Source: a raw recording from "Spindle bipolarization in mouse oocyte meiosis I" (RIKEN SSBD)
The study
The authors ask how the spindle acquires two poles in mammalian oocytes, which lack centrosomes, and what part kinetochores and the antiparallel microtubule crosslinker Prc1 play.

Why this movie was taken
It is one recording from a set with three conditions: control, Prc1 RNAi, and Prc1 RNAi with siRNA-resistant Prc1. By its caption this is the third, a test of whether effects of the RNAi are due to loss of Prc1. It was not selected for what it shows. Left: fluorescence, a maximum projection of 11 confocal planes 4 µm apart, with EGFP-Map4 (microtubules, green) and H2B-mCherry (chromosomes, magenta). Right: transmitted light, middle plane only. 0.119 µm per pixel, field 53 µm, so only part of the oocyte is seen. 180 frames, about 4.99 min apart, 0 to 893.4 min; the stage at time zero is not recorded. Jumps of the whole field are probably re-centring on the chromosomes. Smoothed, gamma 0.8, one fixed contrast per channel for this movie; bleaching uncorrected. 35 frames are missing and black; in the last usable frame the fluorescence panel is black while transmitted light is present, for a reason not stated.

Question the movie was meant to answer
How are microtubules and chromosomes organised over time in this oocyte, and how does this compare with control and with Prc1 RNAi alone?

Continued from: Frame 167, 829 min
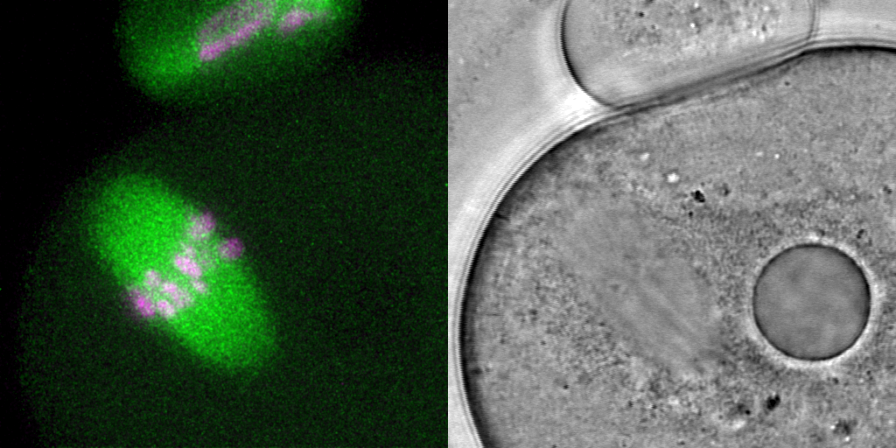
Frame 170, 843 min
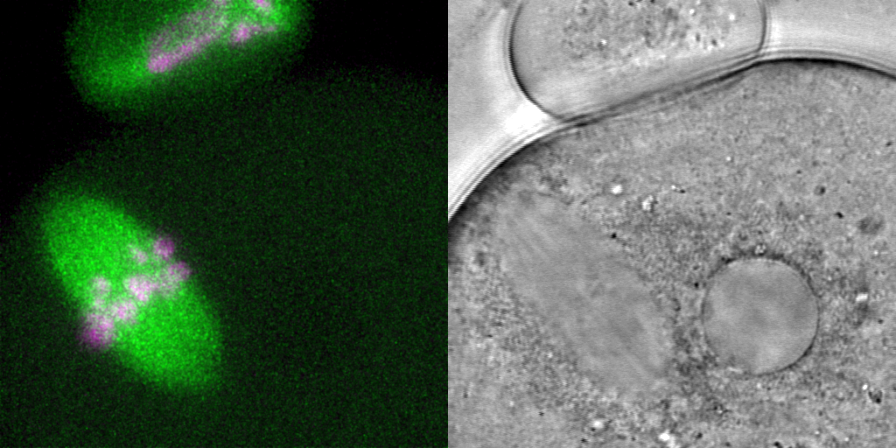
The oocyte keeps its metaphase II-like spindle in steady state, and the chromosome excursion at 829 min reverses. The mass that had stepped out on the inclusion-facing flank is back beside its neighbour by 834 min: their spacing falls from about 4.5 to 3.3 µm and stays near 3 µm. My caution about separation of a sister pair there therefore looks less warranted. Unequal kinetochore pulling followed by correction probably explains the return, though rotation in depth remains possible.

On the other flank, an H2B mass projects beyond the Map4 edge, probably chromosome arms or a peripheral chromosome, while a smaller one sits slightly toward the cortical pole by 843 min. The rest stay in the band, with no anaphase.

The Map4 array remains about 29 µm long at an almost unchanged angle, so turning has paused. Striations now show in both spindle halves, but a focus shift could explain their clarity. The polar body shows no clear reorganisation. Rescue remains unjudged.

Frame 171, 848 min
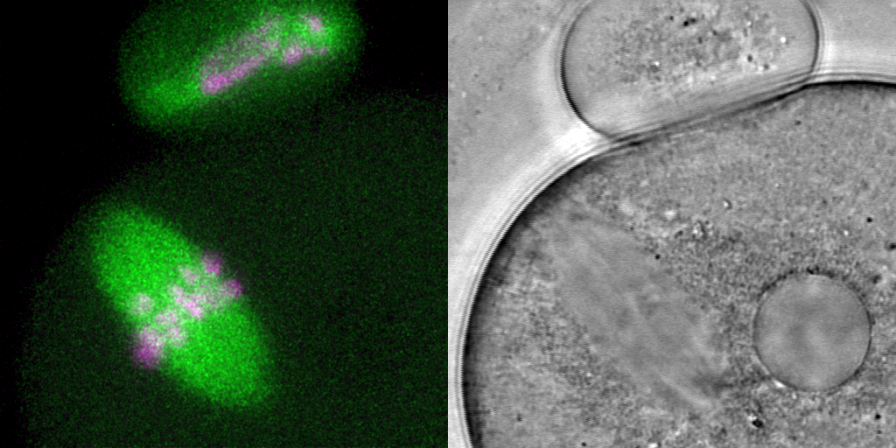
The oocyte holds its metaphase II-like spindle in steady state for another five minutes. The spindle, smooth inclusion and polar body shift together with the field, so the spindle has not detectably turned or migrated. Its Map4 array stays bipolar, at about the same length.

Within the plate, the small H2B mass on the flank away from the inclusion, already slightly cortical at 843 min, sits roughly 1 µm farther out, while neighbouring central masses resolve into more lobes. Unequal kinetochore pulling may contribute, but slight rotation in depth could produce both changes. The pair on the inclusion-facing flank keeps its spacing, so nothing suggests sister separation there.

More of the cortex beside the spindle is now in view, and it stays smoothly curved, with no second polar-body bulge, as continued Emi2-dependent arrest would predict. The polar body keeps its H2B bar, paler area and clumps, with no organised spindle. This sustained bipolarity adds no new test of rescue.

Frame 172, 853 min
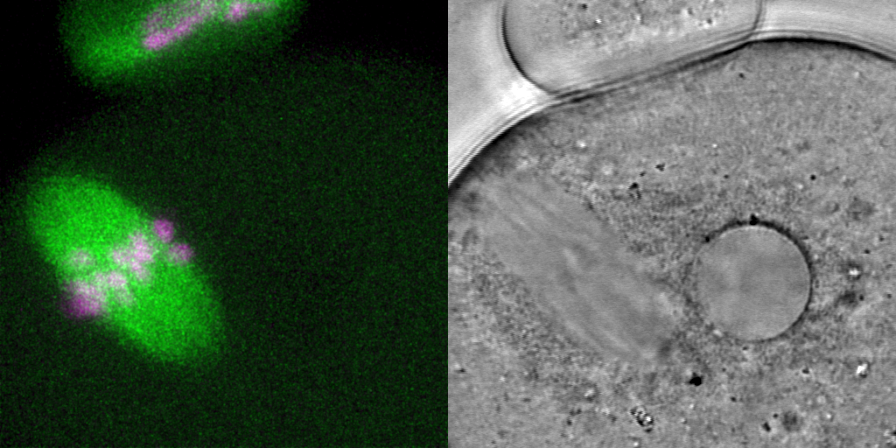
The oocyte keeps its metaphase II-like spindle bipolar, and the chromosomes rearrange within it. On the inclusion-facing flank, two H2B masses move together by about 2 µm toward the inner pole, still roughly 3.5 µm apart, and the one nearer that pole now stands clear of the central chromosomes. The opposite flank shifts slightly the other way, so the plate tilts by roughly 10° in projection. Meanwhile the Map4 array keeps its length and its axis turns about 5° in the sense of the earlier swing, a first hint that turning is resuming.

Unequal kinetochore pulling at the two flanks could shear the plate like this. The array rolling about its own axis would also change a projected plate, and would explain why central masses regroup at the same time; one five-minute step cannot separate these.

Striations in transmitted light run along more of the spindle, consistent with aligned bundles, though focus may have shifted. Sisters have not separated into two sets, so metaphase II arrest remains likely. Rescue remains unjudged.

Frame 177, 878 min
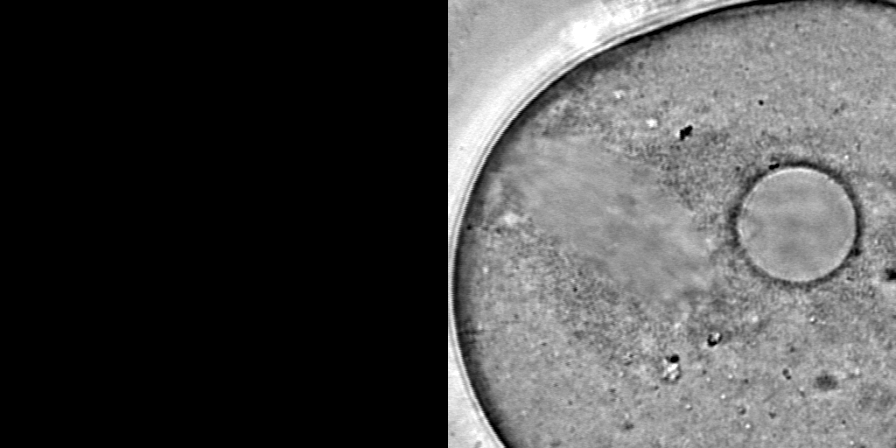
The oocyte keeps its metaphase II-like spindle bipolar, and the spindle has resumed its slow turn. By 873 min the Map4 array has swung about 10° relative to the polar-body contact, its cortical end moving away from the polar body as before, with length still near 29–30 µm. Cytoplasmic flow may drive this, but by 873 min the polar body's edge overlaps the oocyte in transmitted light, so rolling or a focus shift could contribute.

The plate tilt at 853 min was temporary: the plate lies nearly square across the axis again by 868–873 min. The inclusion-facing H2B masses stay about 3–4 µm apart, and no sister sets separate.

At 878 min fluorescence is absent for an unstated reason, not evidence of spindle loss: the granule-free spindle zone persists, without a second polar-body bulge.

This oocyte thus built two bipolar spindles, divided once and probably arrested at metaphase II. That is compatible with rescue, but only comparison with control and Prc1 RNAi can establish it.

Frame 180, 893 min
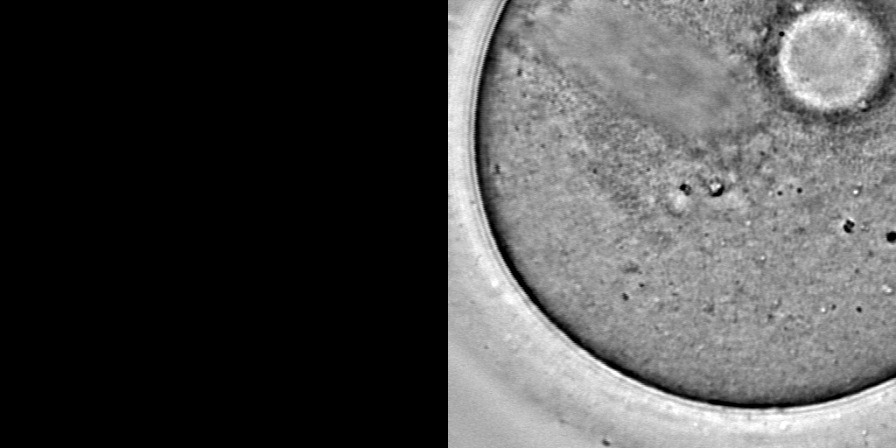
The oocyte most likely still holds its metaphase II-like spindle, but only transmitted light reports on it now, as fluorescence stays absent to the end of the recording. The elongated zone that excludes granules is still there, as expected if packed microtubules keep organelles out. It becomes hard to make out at 883 min and is clear again by 888 min. The inclusion's edge and brightness change at the same time, so the focal plane probably moved; spindle disassembly and regrowth within minutes is unlikely.

The zone remains roughly 30 µm long and keeps its place beside the inclusion, with no clear further turning. The cortex in view stays smooth, without a second polar-body bulge, although the cortex at the spindle's outer end is partly out of the field by 893 min. Continued Emi2-dependent arrest remains the likeliest reading, but chromosome alignment, sister cohesion and Map4 bipolarity cannot be checked after 873 min. These last frames add nothing on rescue, which still needs comparison with control and Prc1 RNAi alone.

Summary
This mouse oocyte, which lacks centrioles, built two bipolar spindles and divided once. Microtubules multiplied around the nucleus, whose nucleolus vanished between 25 and 30 min. A ball of microtubules then elongated to about 40 µm by 145 min, probably through motors and crosslinkers sliding antiparallel microtubules. Chromosomes stayed scattered along it and gathered slowly: most formed a loose band by 319 min, and the last outlier joined by about 419 min, while the array shortened to about 34 µm. The spindle moved off-centre, and one end neared the cortex by 454 min.

Anaphase began between 459 and 469 min. The sets were about 34 µm apart by 484 min, as cytokinesis pinched the microtubules to 4 µm and then 2 µm and formed a polar body. The oocyte dismantled its half-spindle by about 554 min and, without forming a nucleus, assembled another along the length of its chromosome plate, at a steep angle to the old axis. Its chromosomes formed a band by 614 min. This metaphase II-like state persisted to 873 min, the last usable fluorescence, with individual chromosomes stepping out and returning, so arrest is likely.

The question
The movie describes the organisation well: a microtubule ball (65–95 min), a two-ended array around scattered chromosomes (125–240 min), slow alignment (319–419 min), segregation without visible bridges or laggards (469–484 min), and a stable second bipolar spindle (614–873 min). Poles stayed broad in meiosis I, and precise attachments, chromosome numbers and Prc1 were not visible.

Set beside one control and one Prc1-RNAi-only oocyte, it looks rescued in two respects. First, its array elongated about 95 min after nuclear breakdown. The control did so within about an hour, then rounded up and elongated again. The RNAi-only array stayed round for over four hours, although it did later become bipolar and align chromosomes. Second, it pinched a compact midzone and kept its polar body, as the control did. The RNAi-only oocyte entered anaphase about 100 min later, stretched its chromosome sets to about 38 µm across a poorly focused bridge, lost its bulge and gathered both sets into one rounded array. The match to control is not perfect: this spindle was longer and narrower (about 41 against 33 µm) and its last chromosome aligned late. Excess Prc1 could explain that, but so could variation between oocytes. With one oocyte per condition and no measure of depletion or re-expression, this supports rescue without establishing it.

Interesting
1. The second spindle turned about 36° between 729 and 824 min, while the polar-body contact stayed fixed, and about 15° more from 848 to 873 min. The angle had already opened by nearly 40° since 579 min, partly because the polar body shifted round the oocyte. The smooth inclusion moved similarly after 729 min, so cytoplasmic flow may carry both. The turn is fairly certain in projection, its cause is not. Tracking granules in 3D with and without actin inhibition would separate flow from cell rolling.

2. Sister products of one division diverged: the oocyte rebuilt a spindle, while the polar body's chromosomes scattered, clumped and from about 739 min formed an H2B bar beside a paler area. Polar-body chromatin may be partly decondensing; I am moderately unsure. Lamin and Cdk1-activity reporters would test this.

3. Alignment took about an hour after the second array appeared (554–614 min), but over four hours in meiosis I. The control oocyte also seems quicker in meiosis II, though less strikingly, taking about two hours. Kinetochores may attach sooner, or single-chromatid-pair chromosomes may be easier to align. Kinetochore tracking and cold-stable microtubule assays across many oocytes would test it.

